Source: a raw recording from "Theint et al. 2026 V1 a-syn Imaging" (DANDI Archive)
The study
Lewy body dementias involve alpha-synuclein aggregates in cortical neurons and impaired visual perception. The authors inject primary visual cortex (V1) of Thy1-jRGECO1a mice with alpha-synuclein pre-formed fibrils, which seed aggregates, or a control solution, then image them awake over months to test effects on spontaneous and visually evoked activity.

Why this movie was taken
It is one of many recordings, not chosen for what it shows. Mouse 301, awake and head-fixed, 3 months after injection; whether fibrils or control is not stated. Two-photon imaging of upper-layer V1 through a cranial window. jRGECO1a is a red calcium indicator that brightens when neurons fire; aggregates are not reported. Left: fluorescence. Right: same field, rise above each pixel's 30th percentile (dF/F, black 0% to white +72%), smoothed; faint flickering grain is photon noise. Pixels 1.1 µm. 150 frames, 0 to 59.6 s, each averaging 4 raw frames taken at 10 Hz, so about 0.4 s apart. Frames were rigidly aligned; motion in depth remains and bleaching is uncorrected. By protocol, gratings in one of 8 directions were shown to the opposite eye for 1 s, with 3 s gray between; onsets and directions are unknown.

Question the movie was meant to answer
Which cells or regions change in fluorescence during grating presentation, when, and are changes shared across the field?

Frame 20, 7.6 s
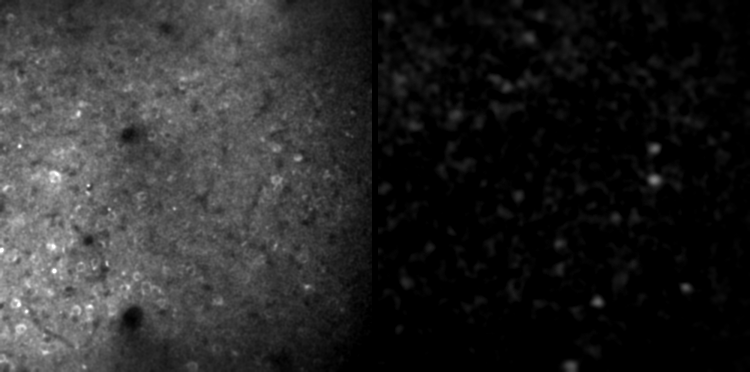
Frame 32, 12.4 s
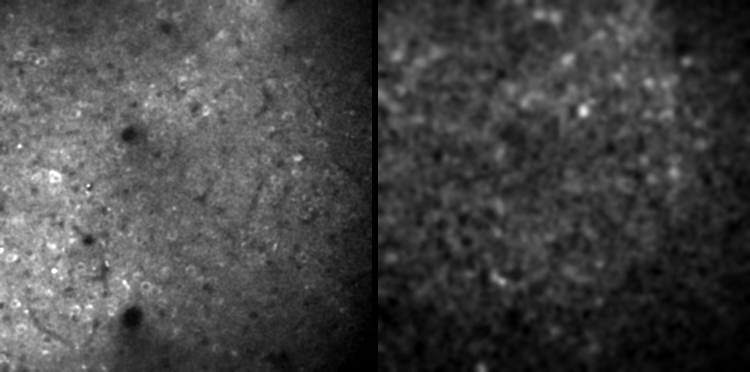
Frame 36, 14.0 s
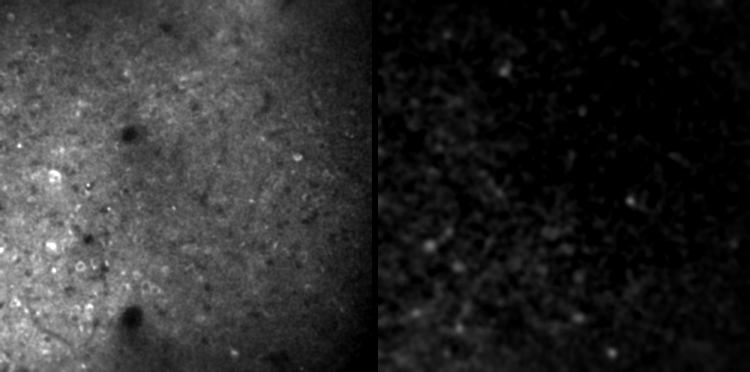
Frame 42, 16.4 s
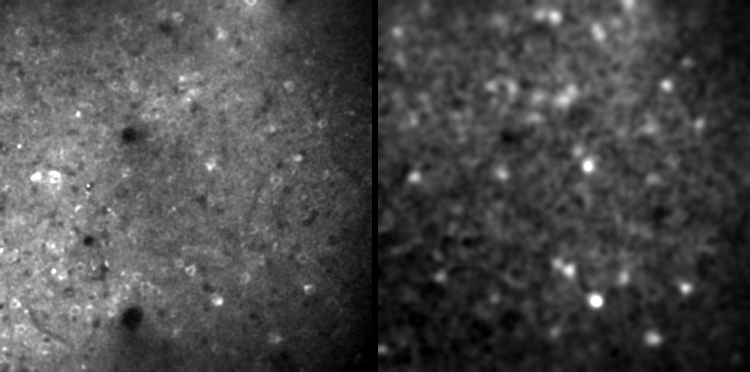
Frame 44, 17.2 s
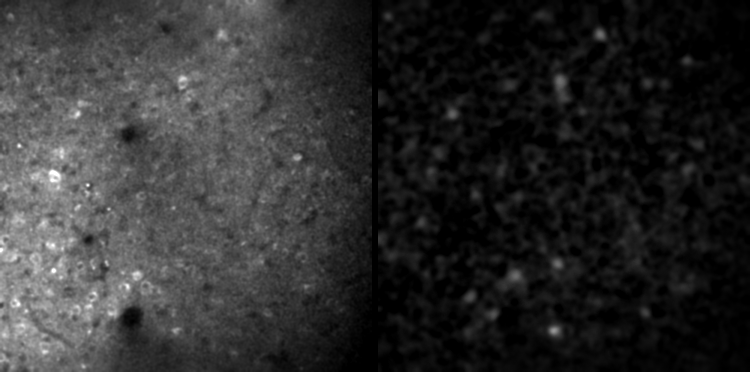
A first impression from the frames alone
A second set of neurons fires about 2.4 s into each cycle, possibly too late for a simple offset response. Seen: as neuropil falls, a familiar set brightens near 6.4, 10.4, 14.4, 18.4 and 22.4 s, and again near 26.4, 46.4, 54.4 and 58.4 s. One soma to the side of the upper vessel is bright at 18.4, 30.4 and 54.4 s, all at phase 2.4 s. Inference: if gratings start near each multiple of 4 s and last 1 s, this set fires about 1.4 s after grating end, whereas cortical offset responses usually come within a few hundred milliseconds. The summary's offset explanation then needs a later onset than assumed. Otherwise it is a delayed rebound, a late recurrent wave, or cells released from suppression. The sensor decays too fast for this to be lingering signal.

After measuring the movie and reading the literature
Late neuron set is real, its lateness unproven
In mouse visual cortex, a distinct group of neurons fires at the same point of every 4-second cycle, but nothing in the recording shows that this is late: it may simply be the response to the 1-second striped pattern appearing or disappearing.

The observation is real. The field brightens and dims every 4 s. Of 308 cell-sized regions, 38 prefer clip phase 2.4 s where chance gives 1.5, and 35 still do when neuropil is removed in a different way; the set's raw, unsubtracted trace also rises there while neuropil falls. The cell between the upper vessel and the edge is up in 12 of 15 cycles. Other late cells are less regular, active in 20-67% of cycles, and they are scattered rather than concentrated low or near vessels. Two spontaneous recordings of the same mouse, processed alike, have no locked cells beyond chance.

What is untested is the cause. Calling the set late requires knowing when gratings appeared, and no stimulus times are in the file. The reader's zero was taken from the bulk brightness rise.

The leading alternative, about 50%, is that these cells simply answer the 1 s grating. A brief locked set exists in 4 of 4 grating movies, with population width 1.0-1.4 s, while the other activity lasts 1.9-2.4 s. With a sensor half-decay of 0.11-0.18 s, the brief one fits the grating better. In 3 of 4 movies the whole neuropil, which gratings are known to drive, peaks together with the brief set.

Several measurements go against this. In the main movie neuropil peaks 1.6-2 s before the brief set. The cycle-selectivity test, repeated with matched cell numbers, favours the brief set in three movies but the broad activity in the main one (z 5.3 against 6.7), and a spontaneous control group reached 5.7, so it decides nothing. The brief set of mouse 284 falls elsewhere on the acquisition clock. The broad 'set' is mostly neuropil, so I do not claim a group of grating-suppressed cells.

An ordinary offset response, with gratings ending near raw 4 s, keeps about 28%. A true response 1.4 s after grating end keeps about 13%, since the main movie's neuropil order is what it would predict; the nearest published case is late activity 0.4-2 s after a 50 ms flash.

Processing does not explain the locking: motion has no step at this phase, and averaging to 0.4 s blurs latency but cannot create a rhythm missing from the controls. Fifteen cycles, about two per direction, are too few to measure tuning. Nothing new is established; the source paper could not be opened, and stimulus logs would settle the question.

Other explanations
1. Ordinary short-latency grating-offset response, about 28%. FOR: recording that began with 3 s gray then 1 s grating would end gratings near raw 4.0 s, just where the main set starts (3.8-4.2 s). AGAINST: neuropil would start rising about 1.5-2 s before the grating. 2. Response about 1.4 s after grating end (reader's rebound, recurrent wave or release), about 13%. FOR: in the main movie the large neuropil rise comes first and neuropil is usually grating-driven; the broad activity has at least as much cycle structure there; late activity 0.4-2 s after a 50 ms flash is published. AGAINST: needs about 2 s of broad response to a 1 s grating with a fast sensor, and in 3 of 4 movies neuropil peaks with the brief set. 3. Anticipation of a regular stimulus, about 4%: FOR, stimulus is regular; AGAINST, nothing specific; not separable without logs. 4. Subtraction, motion or focus artefact, about 3%: FOR, depth motion is uncorrected and surround subtraction can mimic antiphase signals; AGAINST, set survives in raw and regressed traces, no phase-locked motion step. 5. Chance, under 1% (38 of 308 against 1.5 expected). Remainder: other causes, such as movement locked to the stimulus.

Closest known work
Nearest, PMC4537103 (opened, passages): awake mouse V1 gives an early and a late (0.4-2 s) response after a 50 ms grating flash. Same: area, awake state, delayed firing after a brief grating. Differs: 1 s drifting grating here; there the late phase preferentially re-uses early cells, here the sets do not overlap (0 shared, but I excluded late ROIs when defining the early group, so this overlap is partly by construction). PMC6181368 (opened, passages): same sensor line type, layer 2/3 V1, eight grating directions, tuned responses, anesthetized; the ordinary case. PMC5519560 (opened, passages): gratings of 500-600 ms with 1.5 s gray strongly drive layer 2/3 neuropil; agrees with my reading in 3 of 4 movies and disagrees in the main one. PMC6971207 (opened, passages): layer 4, 3 s gratings and 5 s gray; no match in passages read. What is left as new: nothing established; only the possibility of a separate delayed set.

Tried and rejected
Split-half similarity of population cycle patterns and a jump version: not discriminating; spontaneous movies score as high or higher. Distant-pair cycle correlations: first seemed to favour the brief set, but the per-phase maximum was selected and cell numbers differed; repeated at each set's own peak with matched numbers and spontaneous controls it reverses in the main movie and one of four control groups reaches 5.7, so it is rejected as evidence. Broad set as a distinct group of suppressed cells: dropped, as it shrinks to a small residue after neuropil regression in 4 of 4 movies. Could the processing make the result? Averaging 4 raw frames limits timing to 0.4 s, so on/off latency cannot be read; a 4 s cycle is exactly 10 frames, so phases are sampled at the same 10 points each cycle, which cannot create locking absent from spontaneous movies processed alike. Single-plane imaging, no projection. The excerpt holds 15 cycles, about two per direction, too few for tuning. I measured the left panel, 0.05% saturated, not the thresholded dF/F panel.

